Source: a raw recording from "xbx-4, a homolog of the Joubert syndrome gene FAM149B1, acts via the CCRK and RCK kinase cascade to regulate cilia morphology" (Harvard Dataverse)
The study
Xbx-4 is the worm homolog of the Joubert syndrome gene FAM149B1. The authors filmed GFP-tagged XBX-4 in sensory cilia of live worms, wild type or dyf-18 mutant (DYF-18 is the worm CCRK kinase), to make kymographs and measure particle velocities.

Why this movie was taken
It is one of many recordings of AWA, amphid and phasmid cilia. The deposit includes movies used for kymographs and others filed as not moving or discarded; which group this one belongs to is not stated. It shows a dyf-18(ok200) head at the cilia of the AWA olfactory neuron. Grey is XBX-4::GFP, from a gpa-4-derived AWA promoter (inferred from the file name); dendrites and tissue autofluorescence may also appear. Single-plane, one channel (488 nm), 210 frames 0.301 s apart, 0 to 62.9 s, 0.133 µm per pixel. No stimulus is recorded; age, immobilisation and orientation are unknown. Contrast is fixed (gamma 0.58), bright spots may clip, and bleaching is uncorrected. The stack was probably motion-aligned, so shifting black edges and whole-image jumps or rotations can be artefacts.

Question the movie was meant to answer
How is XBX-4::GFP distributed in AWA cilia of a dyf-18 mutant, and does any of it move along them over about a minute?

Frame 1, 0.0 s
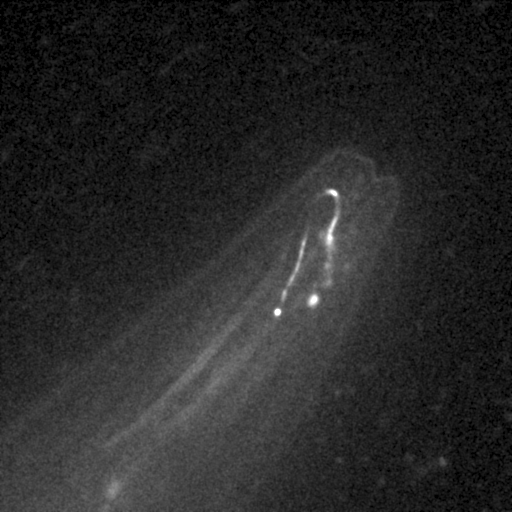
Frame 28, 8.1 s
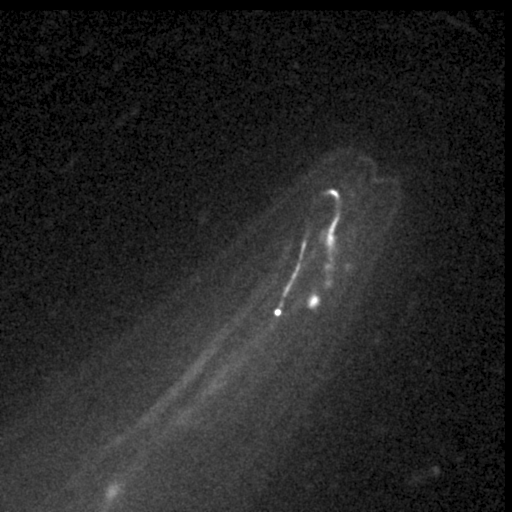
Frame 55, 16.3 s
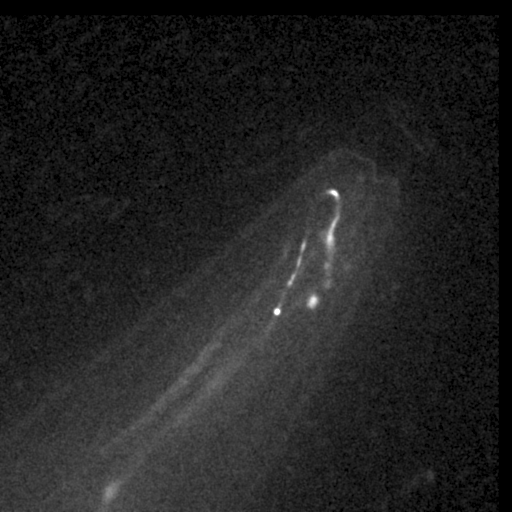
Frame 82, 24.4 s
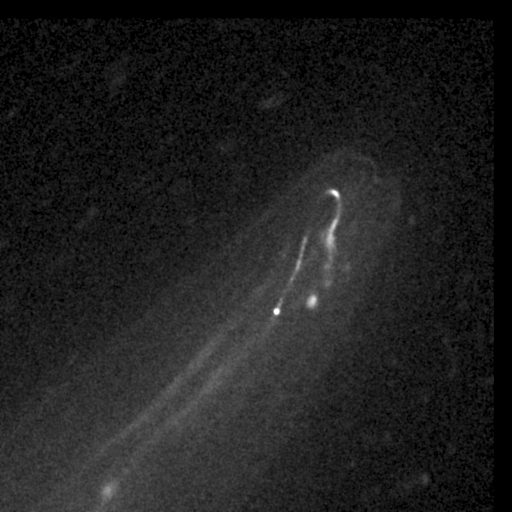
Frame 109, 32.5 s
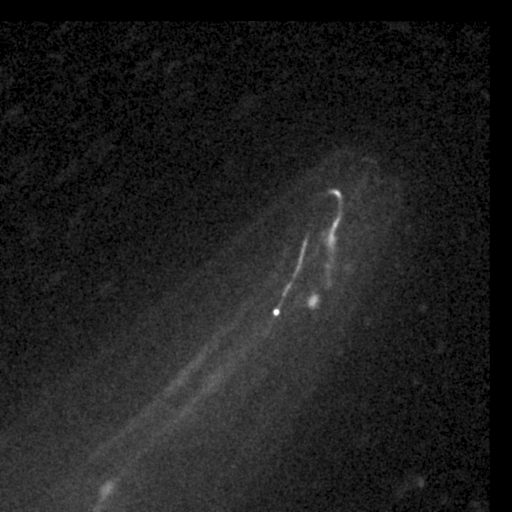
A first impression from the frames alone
One dyf-18 AWA cilium may overshoot the nose and grow back posteriorly as a hairpin. XBX-4 trains run toward the nose in the mid-shaft-to-bend arm and away from it in the slender arm, and a faint blurred curve links the two near the nose. Trains appear at the slender arm's anterior end already moving, as if entering from an out-of-focus stretch. Wild-type AWA cilia are known to branch near the nose, and loss of DYF-18 is known to elongate cilia. A single unbranched cilium folded back on itself would mean that the length defect changes the whole architecture of the antenna. The connection is inference, since no single train was matched across the bend.

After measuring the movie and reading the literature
Mutant cilium carries cargo backward past its base
In two of three worms lacking the length-limiting kinase DYF-18, a cilium-like arm near the nose carries cargo toward the body, to behind the bright spot taken as the cilium's base; in one worm it looks like a folded-back cilium, but no cargo could be followed round the fold in either worm.

What is not shown comes first. No cargo train was followed round the bend in any animal (0 of 3). A test that finds 30% shared signal when I inject it found none linking shaft and slender arm (p=0.57 whole movie, p=0.13 before the 35 s brightness event), and reverse-order matches were larger. It also fails in movie 014, where the loop shape is visible, so blur or branching may hide a real link; still, the result counts against the hairpin. There is no base marker, no membrane marker, one focal plane, and no usable wild-type control for motion.

What is seen is posterior transport. In the slender arm 87% of the motion energy points away from the nose, against 45-55% when time is shuffled. Trains speed up from 0.85 to 1.65 µm/s, correlate across the bright spot at the arm's posterior end and go on for about 4 µm, to 30 µm behind the nose; the bright spots lie at 19 and 23 µm. A retrograde train reaching its base should not do that. The likeliest reading is a cilium growing backward with outward trains.

Animal 014 agrees. Shaft, bend and return arm lie in focus as one shape. Trains move toward the nose at about 1 µm/s and then away from it at 1.65-1.75 µm/s over 16 µm, reaching 29 µm behind the nose with the bright spot at 11 µm. Some tracks go the other way. So long posterior arms with outward-looking trains occur in 2 of 3 mutant animals. Movie 017 is the main animal at another plane, with posterior trains on a thin line that may continue the arm. Movie 040 does not show it; its short strands give mixed directions.

The main rival is the contralateral AWA: a second dendrite ends beside the arm's anterior end. I put the single hairpin at 50% and this at 28%. Single-plane imaging could also make two crossing processes look joined. Alignment or averaging could not create opposite directions in one frame.

Cause is untested. Wild-type 047 has a thin posterior branch, and no trains were resolved in the wild-type processes I measured, so specificity to dyf-18 cannot be claimed. "Unbranched" is not supported: 014 has side loops and splayed strands.

The nearest paper opened, PMC9391949, reports elongation of cilia including AWA in this pathway. What may be new is the backward reach and the direction of transport. The source paper could not be opened, nor the 2019 study found. A z-stack with transition-zone and membrane markers would decide.

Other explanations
(a) The arm belongs to the contralateral AWA cilium, also growing posteriorly: a second faint dendrite ends near (294,236) beside the arm's anterior end. About 28%. Fits the null train matching. No trains on that dendrite. Also a posterior process, but not a hairpin of this shaft.
(b) Ordinary cilium with base at spot A and retrograde trains: about 10%. For: 1.65 um/s is also within what I recall for retrograde transport (not checked here). Against: trains continue 4 um past A without slowing and almost none go the other way.
(c) Branch from the shaft shoulder through the faint oblique line: about 6%. Against: trains already move anterior of the junction; none resolved on the line.
(d) Ectopic branch from the periciliary compartment, as in IFT mutants (PMC11593760): about 6%. Against: trains enter from the anterior end.
(e) Ordinary wild-type recurrent branch: cuts across these. 047 has a thin posterior branch, fraction 0.49, no trains resolved. Posterior growth alone may therefore be normal.
(f) Artefact of processing: alignment cannot make opposite directions in the same frames, and time-shuffling abolishes the signal. Single-plane projection could make two crossing processes look joined at the bend, in the main movie and in 014; this is not excluded. In 014 each frame is a mean of three raw frames (0.1 s apart), too short to create the direction. The time-averaged image could exaggerate the faint curve. High-pass filtering suppresses static or slow signal, so only trains are judged.

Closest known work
Nearest opened: PMC9391949 (read). It says loss of dyf-18 or dyf-5 elongates cilia, refers to an elongated AWA phenotype, and states that DYF-5 overexpression in dyf-18 inhibits AWA elongation and promotes branching. Same: allele, neuron, elongation. Left as possibly new: outward trains running posteriorly behind the base-like spot. Its figures were not viewable and may show curled cilia.
PMC11593760 (passages): ectopic AWA branches from the periciliary compartment on IFT loss; different origin.
PMC13126320 (passages): xbx-4 regulates AWA cilium shape and length; no loop in the passages.
PMC13732483 (passages): altered elongation trajectories of channel cilia after OSM-3 restoration; other neurons.
PMC11217292 (passages): DYF-5 loss gives long cilia.
PMC6624019 (passages): wild-type AWA cilia highly branched.
PMC3555962 (not opened; search abstract): OSM-3 alone moves faster in distal segments.
Maurya 2019 was not found by search and not read.

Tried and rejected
Train matching across the bend: unstacked, pixel map and stacked with power check and corrected null, all null in the main movie; null also in 014. My earlier wording that the few above-null pairs had inconsistent lags was too dismissive: two pairs agreed (13.2 and 15.0 s), but slender-arm positions are not independent and the result did not survive correction. Earlier "over 20 um" for the 014 return arm is narrowed to the 16 um measured. Oblique line and faint left dendrite: no trains. Wild-type motion comparison: no trains detected in the 047 branch or shaft or in 070 strands, so not a control. 040 recurrent strands: mixed directions. 017 as an independent animal: rejected; it registers onto 016 without rotation, though the correlation itself is modest (0.23, against 0.15-0.21 for other movies) and the call rests on matching outline, dendrite bead and spot B.

